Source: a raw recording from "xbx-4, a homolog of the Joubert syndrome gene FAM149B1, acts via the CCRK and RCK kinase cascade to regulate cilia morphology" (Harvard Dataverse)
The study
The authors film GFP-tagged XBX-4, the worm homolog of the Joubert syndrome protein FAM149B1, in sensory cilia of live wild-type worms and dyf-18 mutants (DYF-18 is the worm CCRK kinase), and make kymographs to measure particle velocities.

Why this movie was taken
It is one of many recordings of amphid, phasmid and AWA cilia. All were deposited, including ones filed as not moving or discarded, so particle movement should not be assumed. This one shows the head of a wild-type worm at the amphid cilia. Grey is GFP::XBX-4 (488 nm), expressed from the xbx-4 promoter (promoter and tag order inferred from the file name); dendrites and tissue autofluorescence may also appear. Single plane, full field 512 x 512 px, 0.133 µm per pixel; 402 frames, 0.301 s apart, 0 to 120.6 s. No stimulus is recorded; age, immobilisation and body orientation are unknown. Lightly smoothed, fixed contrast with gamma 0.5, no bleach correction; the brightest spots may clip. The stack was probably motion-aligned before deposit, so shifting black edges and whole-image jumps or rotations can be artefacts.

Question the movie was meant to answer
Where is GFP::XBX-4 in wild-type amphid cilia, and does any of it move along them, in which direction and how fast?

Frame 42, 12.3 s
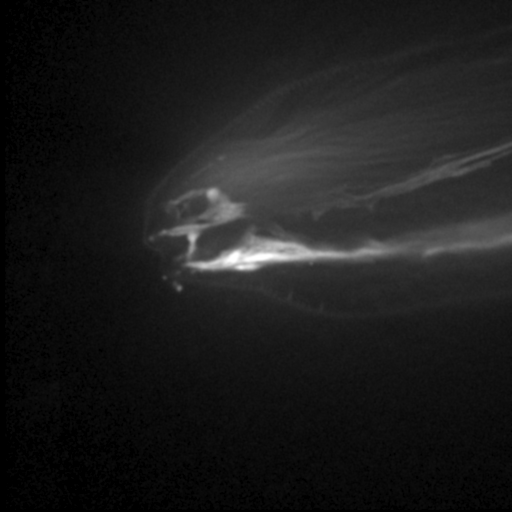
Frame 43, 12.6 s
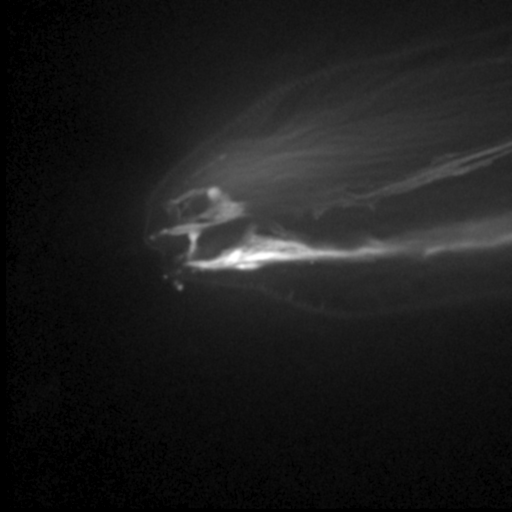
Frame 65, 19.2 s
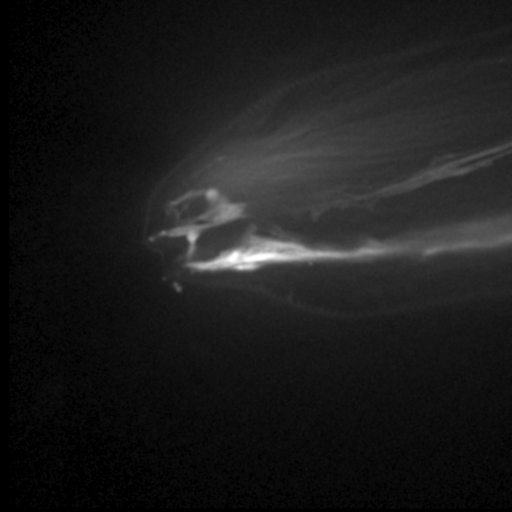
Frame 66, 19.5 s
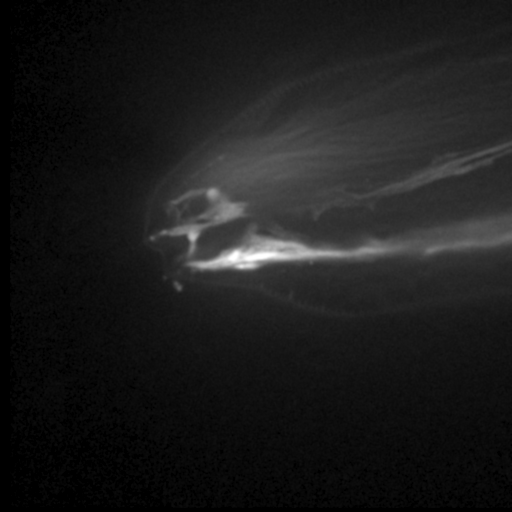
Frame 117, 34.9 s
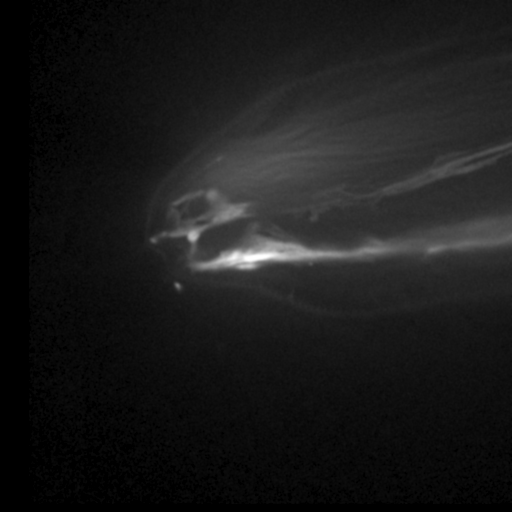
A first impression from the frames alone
XBX-4 moves tipward in sparse runs that are slow for worm IFT. The notes time about a dozen tip-directed runs (near 7.5, 26, 38, 62, 82, 93 and 107 s, among others) with a median near 0.55 µm/s. Worm middle-segment IFT runs at 0.75 to 0.8 µm/s and kinesin-II alone at about 0.5 µm/s (PMC3112216). A steady run over several micrometres argues against diffusion. XBX-4 may join only a slower subset of trains, ride with kinesin-II, or slow the trains that carry it. Cilia tilted out of the plane, low temperature or anaesthetic could also lower the measured speed.

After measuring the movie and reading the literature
Tipward XBX-4 movement, slower near the base
In one worm, a fluorescent cilia protein moves toward the tips of the nose sensory cilia, at about 0.35 micrometres per second in the inner part and 0.6 in the outer part; this looks like ordinary cilia transport running slowly, but without a second marker the reason for the low speed cannot be told.

What cannot be tested comes first. No IFT protein, ciliary-base marker, z-stack or temperature accompanies this movie, so why XBX-4 looks slow is open. What can be tested is whether it moves, and how its speed varies along the cilia.

It moves. The stack was aligned to whole pixels, leaving a half-pixel sawtooth and jumps; after sub-pixel registration and removal of focus shifts, stripes still run toward the tip. Correlation in space and time peaks tipward in both zones of the lower bundle (p=0.005 each). It persists at lags above one second, where the region behind the cilia is clean (marginal, p=0.049, once a common component is removed). Motion is intermittent or hard to detect: three of six time windows pass by peak height in the inner zone and four of six in the outer.

The reader's 0.55 um/s is a mixture. The inner zone runs at 0.33 (95% 0.27-0.39) and the outer at 0.61 (0.52-0.82); an injected uniform 0.55 would return 0.55 in both. Where both zones pass, in three windows, the outer is faster, once only slightly. Several measurements cut against a tidy slow value: one window has an outer speed of 1.60 that survives the long-lag test, filtering shifts the numbers, and unregistered frames nearly lose the outer signal. Of seven listed run times, four have a tipward line above a lenient null, two have none, and near 26-28 s the stronger inner streak goes baseward. 'Sparse' and 'a dozen' are not shown.

Could processing have made this? Averaging did make the single 0.55. Alignment drift is usually tenfold or more too slow, though faster resets occur near frames 85-93, inside a window that shows no significant motion. A single plane could slow fibres that tilt near the base.

Other movies help little. One of three wild-type movies, 131, repeats 0.35 um/s in its inner zone, weakening to p=0.066 in one control. Faster signal in movie 130 failed the control and is withdrawn. One dyf-18 cilium shows 0.30. Two movies are untestable.

Outward acceleration is expected: trains crawl through the transition zone and speed up as OSM-3 takes over (PMC11043347). Yet the slow stretch here is longer than published and the outer speed about half the usual value. Ordinary IFT in a slow worm is likeliest; an XBX-4-specific slow class is possible but untested. The archive declares XBX-4 movement and velocities as its subject; the paper could not be opened.

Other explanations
1) XBX-4-specific slow trains, or trains slowed by XBX-4, ~14%. For: slow in 133 in both zones, and in the inner zone of 131. Against: one 133 window at 1.60 um/s; no direct test, and absolute speeds are compared with other laboratories' worms.
2) Kinesin-II alone, ~5%. Published osm-3 middle-segment speed is 0.55, equal to the pooled value. Against: a single uniform speed is not what is measured, and motion continues near the tip.
3) Tilt or local curvature, ~12% as main cause. The lit front is ~7 um against a usual ~7.5 um (established knowledge), so uniform tilt should cost little if the base is placed correctly; fanning at the base could slow the inner zone only. No z-stack.
4) Alignment, focus or flicker artefact, ~6%. Drift is usually 1 px per ~15-50 frames (~0.01-0.03 um/s), but around f85-93 resets come every 1-4 frames (~0.1 um/s or more). The long-lag and control-region tests argue against it.
5) Diffusion, ~3%: no baseward counterpart in the ensemble, although single baseward streaks occur.
Temperature, anaesthetic, health or a wrong pixel calibration are part of the best explanation. Published IFT used 10 mM levamisole at 21 C and the same laboratory used 10 mM tetramisole elsewhere, so anaesthetic alone is a weak account.

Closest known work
Nearest: PMC11043347 (opened), single-molecule kinesin-II, OSM-3, dynein and tubulin in C. elegans chemosensory cilia: slow through the transition zone, then accelerating. Same: slow near base, faster outward. Differs: other proteins, slow zone ~1 um.
PMC3112216 (opened): XBX-1::YFP 0.77 middle and 1.30 distal; osm-3 0.55; 10 mM levamisole, 21 C, 0.3 s/frame. Same: tipward speed step. Differs: about twice as fast.
PMC5331336 (opened): trains decelerate in the transition zone.
PMC9391949 (opened): XBX-4 regulates DYF-18; no XBX-4 speed in passages read.
PMC13126320 (opened): xbx-4 behaviour; no transport data in passages read.
PMC11593760 (opened): same laboratory's IFT method, template-matching alignment and manual tracks; no speed values found.
PMC10828889 (opened): tetramisole dose does not significantly alter axonal transport of TIR-1; not cilia.
PMC6624019 (opened): no match for velocity terms.
Left as new, at most: the zone-split speed of GFP::XBX-4 in this one recording.

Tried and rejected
WITHDRAWN from my first version: that movie 130 shows faster tracks and so argues against general slowness. It failed the long-lag test, and short-lag peaks at 1 um/s or more also appear in a control region.
Single-line picking: too insensitive, so not used for ensemble speeds or counts. 'Mid' path: crosses the saturated core; its 3-6 um peak at 2.55 um/s is flicker. Movies 134 and dyf-18_108: nearly equal scores in both directions. Wild type versus dyf-18 speed: one usable short mutant cilium. Retrograde speed: one convincing baseward streak. Searches for XBX-4 speeds and for anaesthetic or temperature effects on IFT found nothing direct.

